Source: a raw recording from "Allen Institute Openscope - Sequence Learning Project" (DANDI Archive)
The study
Head-fixed mice on a running wheel passively watch three 2 s natural movie clips (A, B, C) while two-photon imaging covers four visual cortical areas at two depths each. Random-order sessions come before and after training on the fixed sequence A-B-C. It asks whether cortical neurons come to predict a learned sequence, and whether this is common to several areas.

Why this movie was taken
One of many recordings, not chosen for its content; random order with grey screens, no earlier training on record. Awake male mouse 690567, 140 days, Cux2-CreERT2;Camk2a-tTA;Ai93, V1, 163 µm deep, 49 min into the session. GCaMP6f in upper-layer excitatory neurons brightens when a cell fires. Left: fluorescence. Right: dF/F against each pixel's clip median, 0% (black) to +62% (white); flickering speckle is noise. 142 frames, 0-59.32 s, about 0.42 s apart, each averaging 4 raw frames; 1.21 µm pixels; motion-corrected, smoothed. Onsets (s): B -1.2; C 0.8-6.8 (four); B 8.8, 10.8; grey 12.8; C 14.8; grey 16.8, 18.8; then every 2 s from 20.8: A C B grey A B grey A C A A B C B grey grey B C B grey. Running is intermittent: 3 s means 0-53 cm/s, near 0 at 30-33 and 45-51 s.

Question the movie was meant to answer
Which structures change in fluorescence, when, and is there any relation to clips, grey screen or running?

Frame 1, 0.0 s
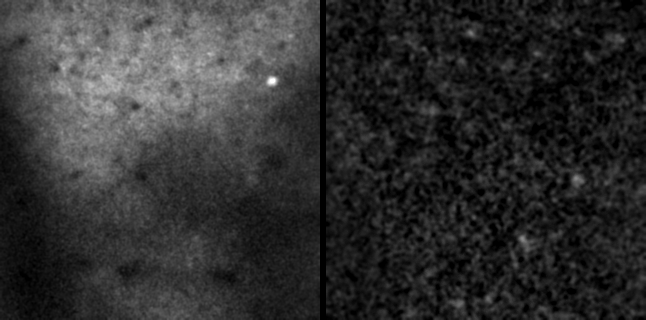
The tissue is upper-layer visual cortex, where excitatory pyramidal neurons lie in a dense felt of dendrites and axons. When one of these neurons spikes, calcium enters through voltage-gated channels and binds GCaMP6f, so fluorescence rises within tens to hundreds of milliseconds and decays over several hundred more. Each reading is therefore a smoothed trace of recent firing. In mouse V1 generally, layer 2/3 cells fire sparsely, each driven by particular features in its patch of visual space, and running often raises their gain. The recording tests whether activity follows the clips, the grey screen or running; with random order and no earlier training on record, a learned A-B-C prediction is not expected.

Clip B has been on for 1.2 s, and the population is mostly quiet. Labelled neuropil gives the diffuse baseline glow, while small dark gaps are probably vessels or unlabelled cells, and the broad dim region probably lies beneath a surface vessel that blocks light. Only a few soma-sized spots stand modestly above their own medians, the clearest within the dim region, consistent with a few recently active neurons. The brightest body shows no matching dF/F rise: it is near its usual level, perhaps a GCaMP-overfilled cell or autofluorescent material. One frame cannot link any spot to clip B.

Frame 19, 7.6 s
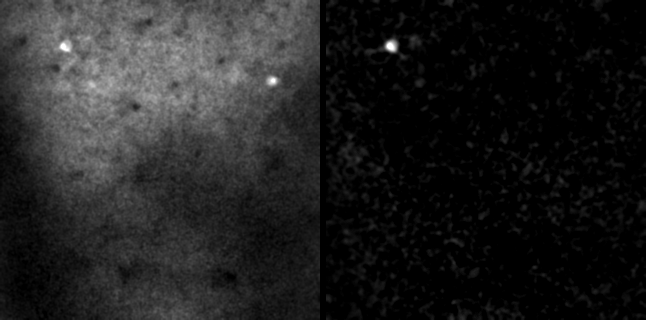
Across four consecutive showings of clip C, firing passes between small sets of neurons while most of the population stays quiet, but one cell begins to look clip-timed. Late in B and at the switch, upper-left neurons fire at 0.4 s and a dim-region cell at 0.8 s; these have largely faded by 1.3 s. One neuron at the edge of the dim region then bursts at 1.7, 3.8 and 5.5 s, 0.7-1.0 s into each of the first three Cs, and sinks close to its median between them as its calcium clears. It is silent at 7.6 s, 0.8 s into the fourth, so a feature early in C probably drives it, though not reliably.

Two other cells are briefly active near the base of the field, one at 5.0 s and another at 6.3 s. At 6.7 s, 1.9 s into the third C, a previously quiet upper-left neuron reaches the top of the dF/F scale and is gone by 7.6 s. Now a different upper neuron does the same, probably after a burst of spikes.

Adaptation, running or spontaneous firing could explain the turnover. Background dF/F dips field-wide by about 5-7% at 2.1-2.5 s and again at 4.6 s, late in two successive Cs, so clip-linked neuropil activity or stray screen light is possible. The constant bright body still shows no response.

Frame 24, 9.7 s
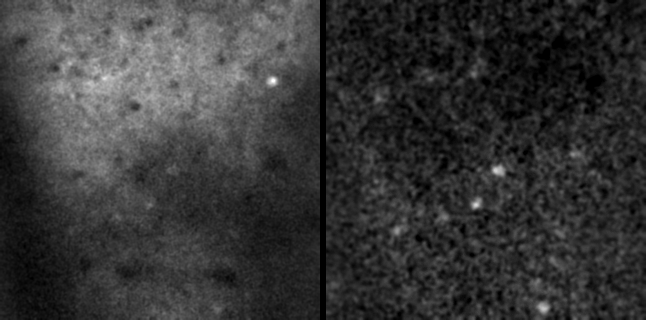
Firing passes to a new set of neurons as clip C gives way to B at 8.8 s. The upper neuron active at 7.6 s dims by 8.0 s and is near its median by 8.4 s, as expected if a brief burst ended and calcium was cleared. Two other upper neurons peak at 8.8 s, too close to the switch for B to be the likely driver. The stronger one is the upper-left cell that burst at 6.7 s, 1.9 s into the previous C; firing again 2.0 s into this C points to a feature late in C. A separate neighbour of the weaker one was active at 8.4 s. All fade quickly.

By 9.7 s, 0.9 s into B, two neurons in the dim region and one near the base stand out, with fainter candidates nearby. This delay fits a response to B, but they sit in different places from the cells raised 1.2 s into the earlier B, so they are not a repeat of those.

Background dF/F also rises from 9.3 s, mostly in the lower, dimmer tissue. From 8.8 to 9.7 s the darkest tissue gains about as much raw signal as the brightest, near 320 and 350 units, which fits stray screen light added evenly across the field better than neuropil input or a focus shift, either of which should scale with tissue brightness. In another visual area of this mouse, B likewise adds nearly equal light to dark and bright tissue.

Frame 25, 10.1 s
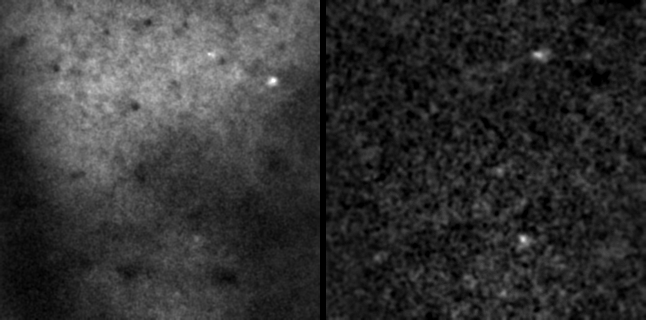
Still within clip B, firing passes to yet another pair of neurons while the previous set falls silent. Of the two cells in the dim region, one drops to a faint remnant and the other to background within 0.4 s, and the neuron near the base also returns to its median. Loss this fast fits short bursts followed by calcium clearance and GCaMP6f unbinding. Meanwhile, an upper neuron and one in the lower tissue jump well above their medians, the upper one strongly enough to show in raw fluorescence, so both probably spiked within the last few hundred milliseconds.

Both rise about 1.3 s into B, with no switch of clip, so clip onset alone is an unlikely trigger. The lower one sits exactly where a weak spot stood 1.2 s into the previous B, so a feature at this point in the movie is a good candidate for that cell; spontaneous or running-related firing remains possible. The B starting at 10.8 s offers a test: stimulus-locked cells should tend to recur near 11.7 and 12.1 s.

The background has begun to ease only in the darker tissue. The brightest tissue, richest in labelled processes, still gains signal, so neuropil input probably adds a later component to any screen light.

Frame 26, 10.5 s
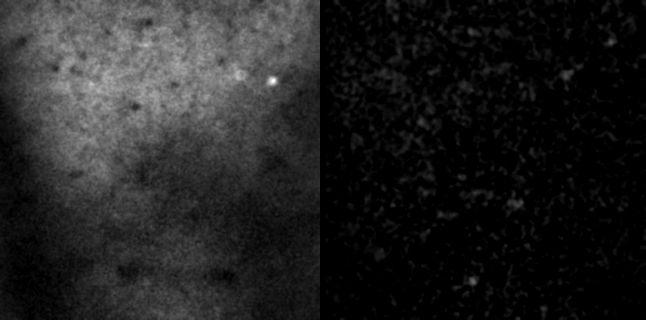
The two neurons that flared at 10.1 s have stopped firing strongly: both are lost in the background one frame later, fitting brief bursts. A different upper neuron now stands modestly above its median and shows a faint ring in raw fluorescence, as expected for a soma with GCaMP outside the nucleus. Another, near the base, is also weakly raised. Turnover thus continues 1.7 s into B, without a switch of clip.

The larger change is a field-wide fall in dF/F, with much of the tissue now below its median. It is deepest in the dim lower tissue, where the earlier rise was also strongest. Losing a roughly uniform amount of light would cost dim tissue proportionally more, so changing stray screen light now looks likelier, though lower neuropil activity remains possible. The bright body and vessel-like gaps persist, arguing against a large focus shift. A matching dip near 12.5 s, in the next B, would favour a clip-locked cause.

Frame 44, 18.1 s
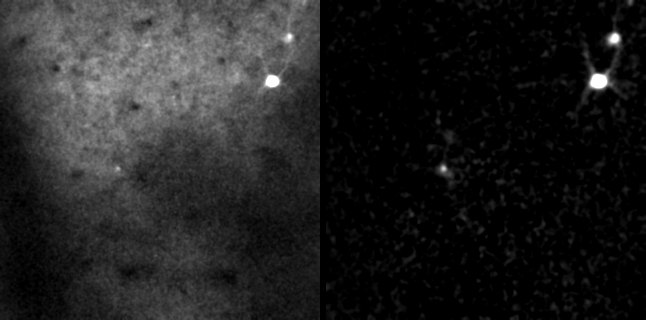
The constant bright body is a living neuron, so my autofluorescence suggestion was wrong. It is quiet at 13.5 s, 0.7 s into grey, but by 13.9 s its soma and radiating dendrites glow, probably because a strong burst back-propagated and opened dendritic calcium channels. By 15.6 s the dendrites have faded while the soma stays bright, as expected if thin processes clear calcium faster. The soma weakens by 16.8 s, then it and its dendrites flare again at 17.7-18.1 s, alongside a neighbour with a visible process that was already rising at 17.2 s.

Both flares begin 0.9-1.1 s into grey, hinting at an offset or grey-screen preference, but spontaneous bursting could explain two events, and the mouse ran fast around the second. Another neuron, at the upper left of the dim region, is active from 13.5 to 14.7 s in the same grey.

A cell at the upper edge bursts at 12.2-12.6 s, late in B. At 16.8 s, 2.0 s into C, the upper-left neuron of 6.7 and 8.8 s fires strongly again with another upper cell. Three bursts at this point in C make a late-C feature its likely drive.

The 9.7 s set does not clearly recur at 11.8 s, weakening B-locking for those cells. The background rise does recur in the lower tissue, favouring a clip-linked cause, whether stray screen light or neuropil input.

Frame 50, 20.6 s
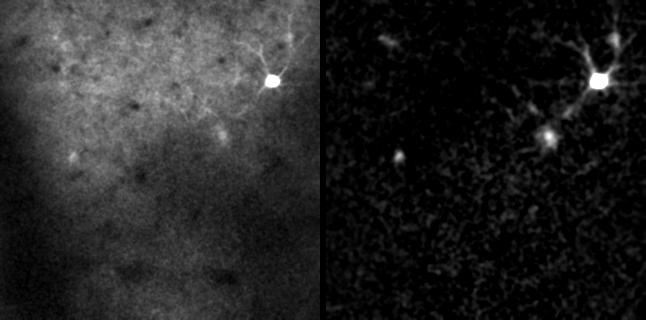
Several neurons fire almost together late in the grey period, unlike the earlier turnover of a few cells. The bright neuron's dendrites lose their signal by 18.5 s, while its soma stays bright and its neighbour fades through 19.4 s. At 19.8 s both rise again, along with cells in the upper and left tissue and a neuron at the dim region's border, whose probable dendrites also light up. Those branches peak by 20.2 s and then weaken while its soma keeps brightening through 20.6 s. Small dendritic volume allows faster calcium changes, although a soma partly out of focus could also appear late. The bright neuron's own dendrites strengthen through 20.6 s, suggesting continued bursting.

This volley comes about 3 s into uninterrupted grey, before A starts, so a fixed clip-offset delay now looks unlikely. Grey preference remains possible, but shared arousal or running could synchronise these cells. Background dF/F also rises at 19.4-19.8 s without a clip change. At 19.8 s bright tissue is raised by nearly three times as much raw signal as dark tissue, so neuropil activity probably adds to the background beyond anything the screen contributes.

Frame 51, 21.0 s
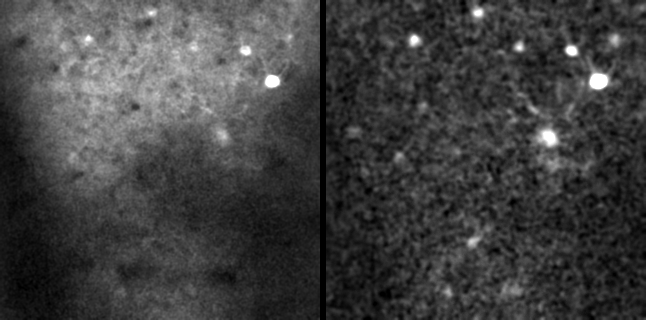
As clip A replaces grey at 20.8 s, a new set of neurons becomes active together. Four upper neurons, silent or barely visible 0.4 s earlier, now stand well above their medians, one beside the bright neuron, while a weaker cell appears in the dim lower tissue. V1 spikes usually follow an image onset within about 0.1 s and GCaMP6f rises soon after, so A's onset could have driven them. A starting after grey again at 28.8 and 34.8 s will test this.

The border neuron's soma brightens further, to its strongest yet, while its branches lose signal. The bright neuron's soma stays high as its dendrites fade, fitting faster dendritic clearance.

Background dF/F also rises by about 13% across the field. In raw signal the brightest tissue gains roughly five times as much as the darkest, so evenly spread screen light can explain only a small part, and strong neuropil input, time-locked to A or carried over from the volley, probably supplies most. The vessel-like gaps keep their usual contrast, so a large focus shift is unlikely, though a small one could help fade the dendrites.

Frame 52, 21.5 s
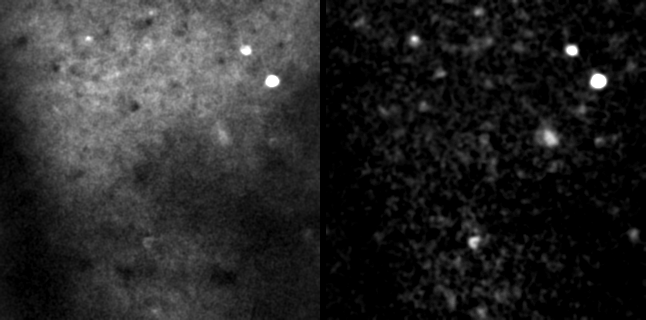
The volley around A's onset is ending, leaving a few cells active 0.7 s into the clip. Two of the four upper neurons that rose at 21.0 s fade, as expected if they fired a brief burst and then cleared their calcium; the upper-left one dims only slightly. The neuron beside the bright one rises further, so it is probably still firing, and the bright soma remains at the top of the scale, where smaller changes cannot be read. The border neuron is now dimming, and the dendrites near these two cells have lost their signal.

One lower neuron also goes against the decline: it strengthens from its faint rise at 21.0 s and its soma shows as a ring, probably GCaMP-filled cytoplasm around a dark nucleus. That fits new spikes, and makes it a candidate for a response to early A.

Background dF/F falls sharply, most in the dim region. Even the darkest tissue loses signal, consistent with less screen light, but the brightest tissue loses about twice as much, so neuropil activity probably fell as well. The vessel-like gaps persist, arguing against a large focus shift.

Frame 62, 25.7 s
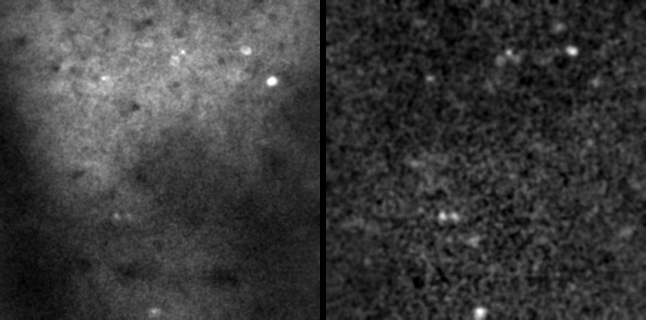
The extended volley has ended, and the population returns to brief bursts passed among small sets of cells through A, C and into B. The bright neuron falls to near its median by 25.7 s. That decline spans seconds, probably reflecting tapering firing, since GCaMP6f clears faster. The cell beside it drops out at 22.3 s, returns at 22.7-23.6 s, vanishes by 24.8 s and peaks again at 25.2 s, suggesting repeated bursts with no single clip preference.

A lower neuron flares late in A and is gone by 23.6 s. The neuron at the dim region's edge that fired in the first three Cs is strong again at 23.1-23.6 s, 0.3-0.8 s into C. It was faintly raised just before, but the repeat supports drive by early C. At 24.8 s, as C ends, the upper-left neuron that fired late in three earlier Cs also returns, beside the upper cell that joined it at 16.8 s.

A base cell bursts at 25.2 s and two adjacent lower spots appear by 25.7 s, 0.9 s into B. This base cell lies well apart from the one active at 9.7 s, so that pattern has not repeated cell for cell. The background, by contrast, follows the earlier B closely: it is up from 25.2 s and high by 25.7 s, favouring a clip-linked cause for much of it.

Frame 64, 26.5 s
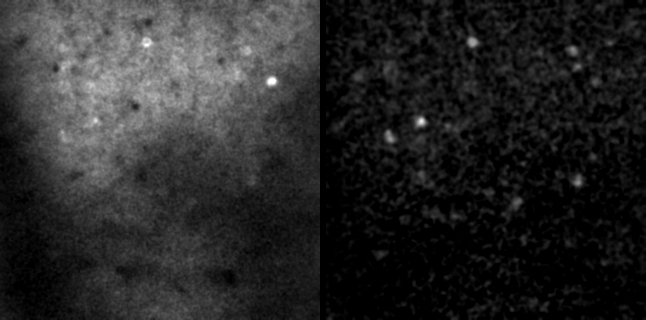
Clip B drives a sequence of neurons that partly repeats the B that began at 8.8 s. The base cell and the paired lower spots fall silent by 26.1 s, 1.3 s into B, as a lower neuron and one at the right of the dim region flare. By 26.5 s the lower neuron is gone and its dim-region partner is fading, while an upper neuron with a ring-shaped soma and two left-hand cells rise.

The lower neuron is the one that flared at 10.1 s, at the same 1.3 s delay, and the upper cell of 10.1 s is weakly raised beside it again. The dim-region cell sits where a spot stood at 0.0 s, 1.2 s into B, and the stronger left-hand cell fired at 0.4 s, 1.6 s into that B. These repeats make particular movie features the likely drive, with responses that fail on some showings, as seen for V1 episodes in natural movies (PMC8397750). The ringed upper soma is not the one at 10.5 s; it is the upper cell active at 16.8 and 24.8 s, so it is not selective for B.

Background also falls sharply at 26.5 s, most in the lower tissue, matching 10.5 s and strengthening a B-locked cause: screen light or neuropil input. The B at 30.8 s, with running near zero, will test movement.

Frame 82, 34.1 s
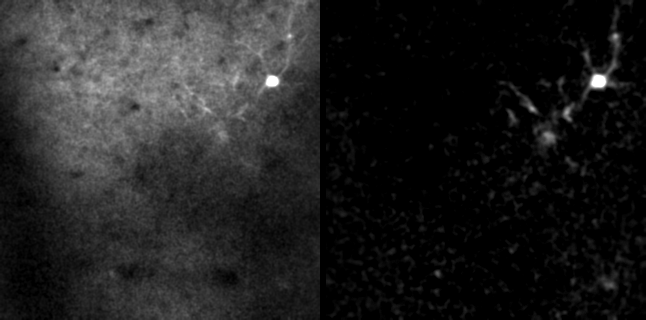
The bright neuron fires strongly again in grey. Its soma stayed near its median from the 26.8 s grey through A and B and as grey began at 32.8 s. It is slightly raised at 33.7 s, 0.9 s into grey, and by 34.1 s it reaches the top of the scale and its dendrites fill, probably through back-propagating bursts. The border neuron and branches near it rise too, repeating their pairing at 19.8 s; shared input or arousal could link them. This is the third clip-to-grey switch followed by a flare starting about 1 s in, but the cell stayed silent throughout the 26.8 s grey, so grey does not reliably trigger it. Running may have resumed after 33 s and could contribute. The cell at the upper left of the dim region that fired at 13.5 s is active in both of these grey periods, at 27.8 and 33.7 s, so a grey preference may not be unique to the bright neuron.

At 29.0 s, A's onset raises background and the lower neuron of 21.5 s, but not the four upper neurons of 21.0 s, weakening my A-onset explanation for them. At 31.6 s, 0.8 s into B with running near zero, the base cell of 9.7 s fires again at the same delay, so B probably drives it without needing locomotion. The lower background rises as before, supporting clip-locked neuropil or screen light over running.

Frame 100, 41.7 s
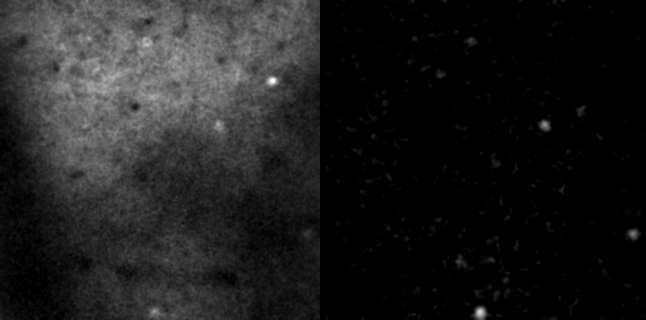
The bright neuron's burst ends and firing returns to small, changing sets of cells through A, C and two further As. Its dendrites have lost their signal by 35.3 s, while its soma weakens over the next few seconds to near its median. The border neuron also fades, and a dim-region cell is strong at 34.9-35.3 s. Two neighbouring upper neurons flare at 37.9 s, 1.1 s into C. At 38.7 s, 1.9 s into C, the upper-left neuron that has fired late in most Cs bursts again.

At 39.1 s, 0.3 s into A, two of the four upper neurons of 21.0 s are active, so A's onset may drive them after all, but not on every showing. The base neuron seen at 25.2 s is raised early in all three As, yet it was already up at 38.7 s, before A began, and had fired early in B, so it is not selective for A. Better candidates are a weak cell at the outer edge of the lower tissue, raised 0.5-1.0 s into every A so far including 20.8 and 28.8 s, and an upper cell near the bright neuron, active at 36.2 and 40.0 s, 1.2-1.4 s into A, and weakly at 21.9-22.3 s.

Background is higher early in A and low by 1.6-1.8 s, as before, further favouring clip-locked neuropil or screen light.

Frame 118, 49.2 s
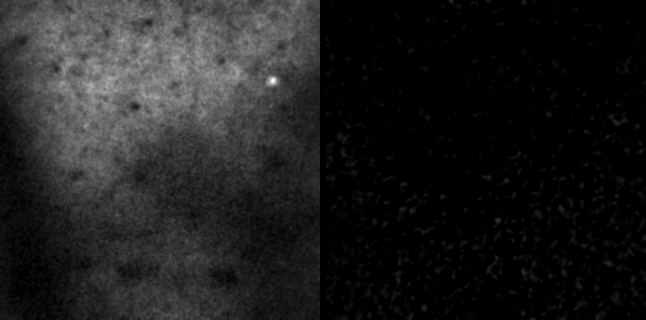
The population falls almost silent as grey begins: at 49.2 s, 0.4 s in, no soma stands out and the bright neuron is near its median. Before that, firing kept passing between small sets of cells. The base and upper cells of 41.7 s give way to a strong left-hand neuron and others at 42.9 s. It was already rising at 42.5 s and B is then only 0.1 s old, so late A is the likelier drive.

At 44.2 s, 1.4 s into B, the neuron at the right of the dim region that fired 1.3 s into B at 26.1 s flares again, along with an upper-left cell seen late in the first B. The right-hand neuron stays silent throughout the next B, so its response is clip-timed but unreliable; that B is one with the mouse still. A different lower neuron bursts there at 47.5 s and is fading by 48.0 s.

The upper-edge cell of 12.2 s fires at 45.9-46.3 s, and at 46.7 s, 1.9 s into C, the late-C upper-left neuron fires once more. These and the 47.5 s burst occur with running near zero, so locomotion is not required. Lower background also rises at 47.5-48.0 s without running while the bright upper tissue rises little, which fits screen light better than neuropil. At 44.2 s bright tissue gains far more than dark, suggesting added neuropil input.

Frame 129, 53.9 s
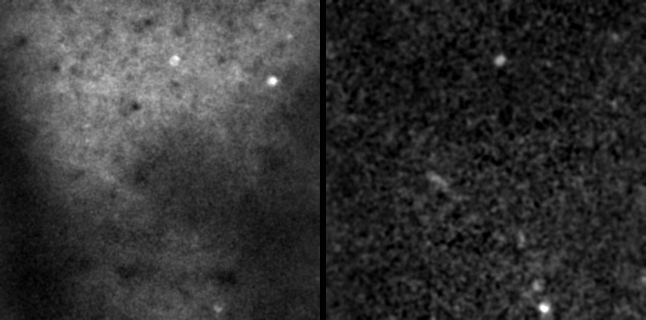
In the stimulus-free grey, the bright neuron and then the border neuron fire strong bursts. The bright neuron goes from its median at 49.6 s to the top of the scale by 50.1 s, 1.3 s into grey, and its dendrites fill. By 50.9 s they have faded while the border neuron's soma and converging branches rise. Branches again clear before somata, which decline to faint remnants by 53.0 s.

This is the fourth of five clip-to-grey switches followed by a bright-neuron flare starting about 0.9-1.3 s in, now with the mouse nearly still, so running, which I suggested at 34.1 s, is not required. A delayed response to clip offset or grey preference gains support, though the 26.8 s failure makes it unreliable, and the further grey from 50.8 s brings no new burst. The staggered order suggests related network drive, not necessarily a direct connection.

The base neuron of 9.7 and 31.6 s fires strongly at 53.4 s, 0.6 s into B, and is still high at 53.9 s beside a weaker cell, with a ringed upper soma and a left-hand process. One identified neuron has now fired 0.6-1.0 s into three Bs, which supports B-locking for that cell, although it skipped others. The background is raised near this delay as before.

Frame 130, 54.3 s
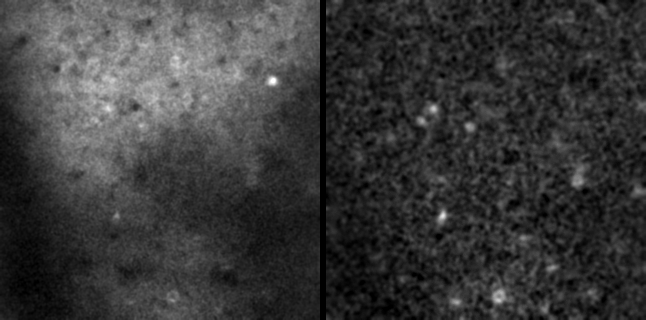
Still within B, firing passes from one small set of neurons to a larger one. The strong base neuron, its weaker neighbour and the ringed upper soma return close to their medians within 0.4 s, and the left-hand process fades, fitting brief bursts followed by calcium clearance. Three neighbouring upper-left neurons, one lower-left neuron and a different base neuron with a ring-shaped soma now rise, so they probably spiked within the last few hundred milliseconds.

The neuron at the right of the dim region also rises, 1.5 s into B, in the same place as at 0.0, 26.1 and 44.2 s, 1.2-1.4 s into B. Two of the upper-left cells likewise fired late in the first B, one of them again at 26.5 s and the other at 44.2 s. Features late in B therefore probably drive these neurons, though none responds on every showing. Resumed running could still add gain. The ringed base neuron lies apart from the one that fired at 9.7, 31.6 and 53.4 s, so activity near the base comes from several cells that must be told apart.

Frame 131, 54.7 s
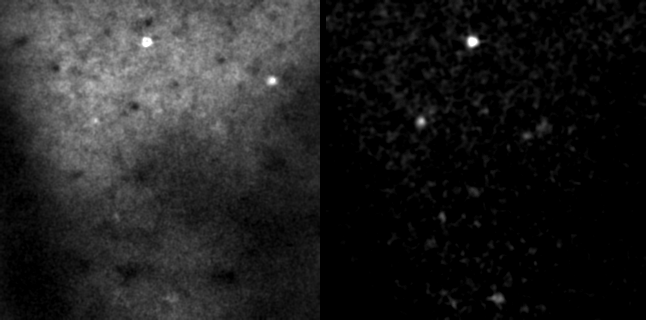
An upper neuron fires a strong burst late in B, 1.9 s after its onset and just before C. Its soma jumps to the top of the dF/F scale within 0.4 s and rivals the bright neuron in raw fluorescence, so it probably fired many spikes, though no dendrites show. It is the ringed upper cell that fired at 26.5 s, 1.7 s into B, but it was also active as C ended at 16.8 and 24.8 s. Late-clip features shared by the movies or spontaneous firing could drive it; the B at 56.8 s will test this near 58.7 s.

Most of the 54.3 s set declines: two of the three upper-left neurons and the right-hand dim-region cell disappear, while the lower-left and ringed base neurons leave remnants. One upper-left neuron strengthens instead. It also fired 1.6-1.7 s into two earlier Bs, so it probably follows a feature late in B.

Background also collapses, most in the dim and lower tissue, as it did 1.7 s into B at 10.5 and 26.5 s. This recurrence supports a B-locked fall in screen light or neuropil input. The vessel-like gaps stay in place, arguing against a large focus shift. Because lost background also lowers somatic dF/F, some of the cells' fading may be exaggerated.

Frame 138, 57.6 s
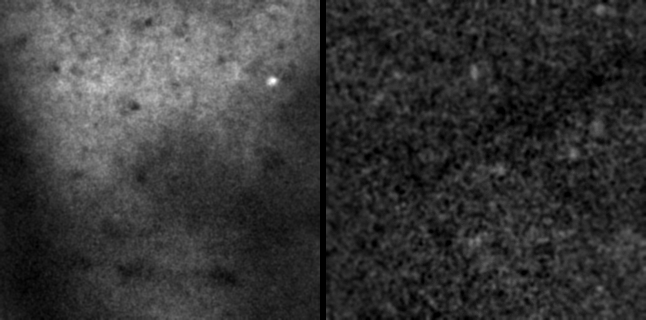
Firing again passes between small groups of neurons, through clip C and into B. The upper neuron that burst at 54.7 s dims to a ring-shaped soma 0.3 s into C, leaves a faint remnant at 0.7 s and is undetectable by 56.4 s, as expected if spiking stopped and calcium was cleared. A base neuron different from the ringed one is active 0.3-0.7 s into C, so base activity as a whole is not specific to B.

Two upper neurons and a cell at the upper edge flare at 56.8 s and largely fade by 57.2 s. They coincide with B's onset too closely for B to be the likely driver. The two upper neurons are the same pair that fired together at 8.8 s, also as C gave way to B. The upper-left one has now fired 1.9-2.0 s into seven of the nine Cs, from 6.7 s onward, whether the next stimulus was B, C, A or grey. A feature at the end of C is therefore its likely drive, not the coming clip. This includes a C with the mouse still, so running is not required.

By 57.6 s, 0.8 s into B, background rises field-wide, repeating the B-associated rise; bright tissue gains more than dark, so neuropil input probably adds to screen light. Only weak somatic candidates appear, and the base cell of 53.4 s is silent, so its response to B is unreliable.

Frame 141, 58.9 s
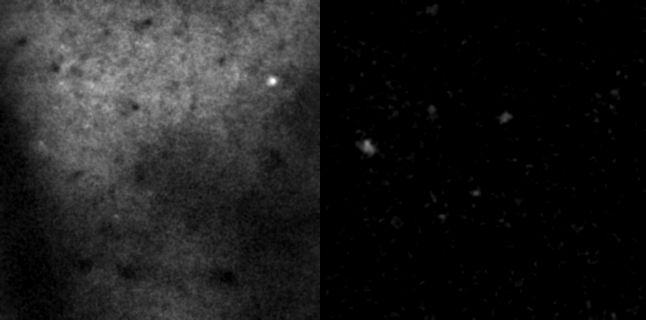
Late in clip B, firing arrives in a rapid succession of neurons and then subsides as grey begins. Two lower neurons, silent at 57.6 s, fire strong bursts by 58.1 s, 1.3 s into B. The one that fades within 0.4 s is the cell that flared at exactly this delay at 10.1 and 26.1 s, so a feature there probably drives it. The other stays strong, so it probably kept firing, and leaves a remnant at 58.9 s; it was also the lower-left cell of 54.3 s, 1.5 s into B. A cell beyond the right of the dim region, faint at 58.1 s, peaks at 58.5 s. It is not the neuron of 26.1, 44.2 and 54.3 s, which stays silent here, but it flared at 32.4 s at almost the same 1.6-1.7 s delay, so it too may follow late B.

The left-hand neuron prominent at 58.9 s was already faintly raised in B, so grey did not start its response. No upper neuron repeats the 54.7 s burst, making reliable B-locking of that cell unlikely.

Background falls from 58.5 s, before grey, and deepens by 58.9 s while vessel-like gaps persist. This again favours clip-linked screen light or neuropil input, and it probably exaggerates the somatic fading.

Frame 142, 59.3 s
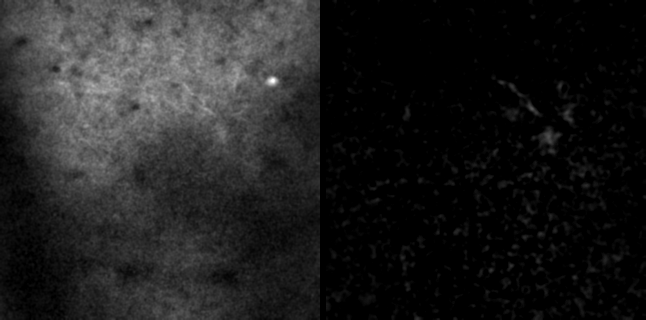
The border neuron's dendrites have probably become active 0.5 s into grey. A thin branch from the upper tissue, also visible in raw fluorescence, points toward a star-shaped patch at the edge of the dim region, with shorter fragments beside it. These lie where the border neuron and its branches lit up at 19.8, 34.1 and 50.9 s. As at 19.8 s, branches appear while the soma is still poorly defined, fitting a burst that raises calcium first in small-volume processes. The bright neuron stays near its median, so it need not lead, which weakens the staggered order I drew on at 53.9 s.

A small focus shift could also help reveal these fibres, but the vessel-like gaps keep close to their usual contrast, so a large one is unlikely. The left-hand neuron is lost within 0.4 s, as expected if its burst ended and calcium cleared. Faint dF/F also returns to the lower tissue, so the deep dip is easing.

The recording ends before the 0.9-1.3 s into grey at which the bright neuron's flares began, leaving its delayed response untested here.

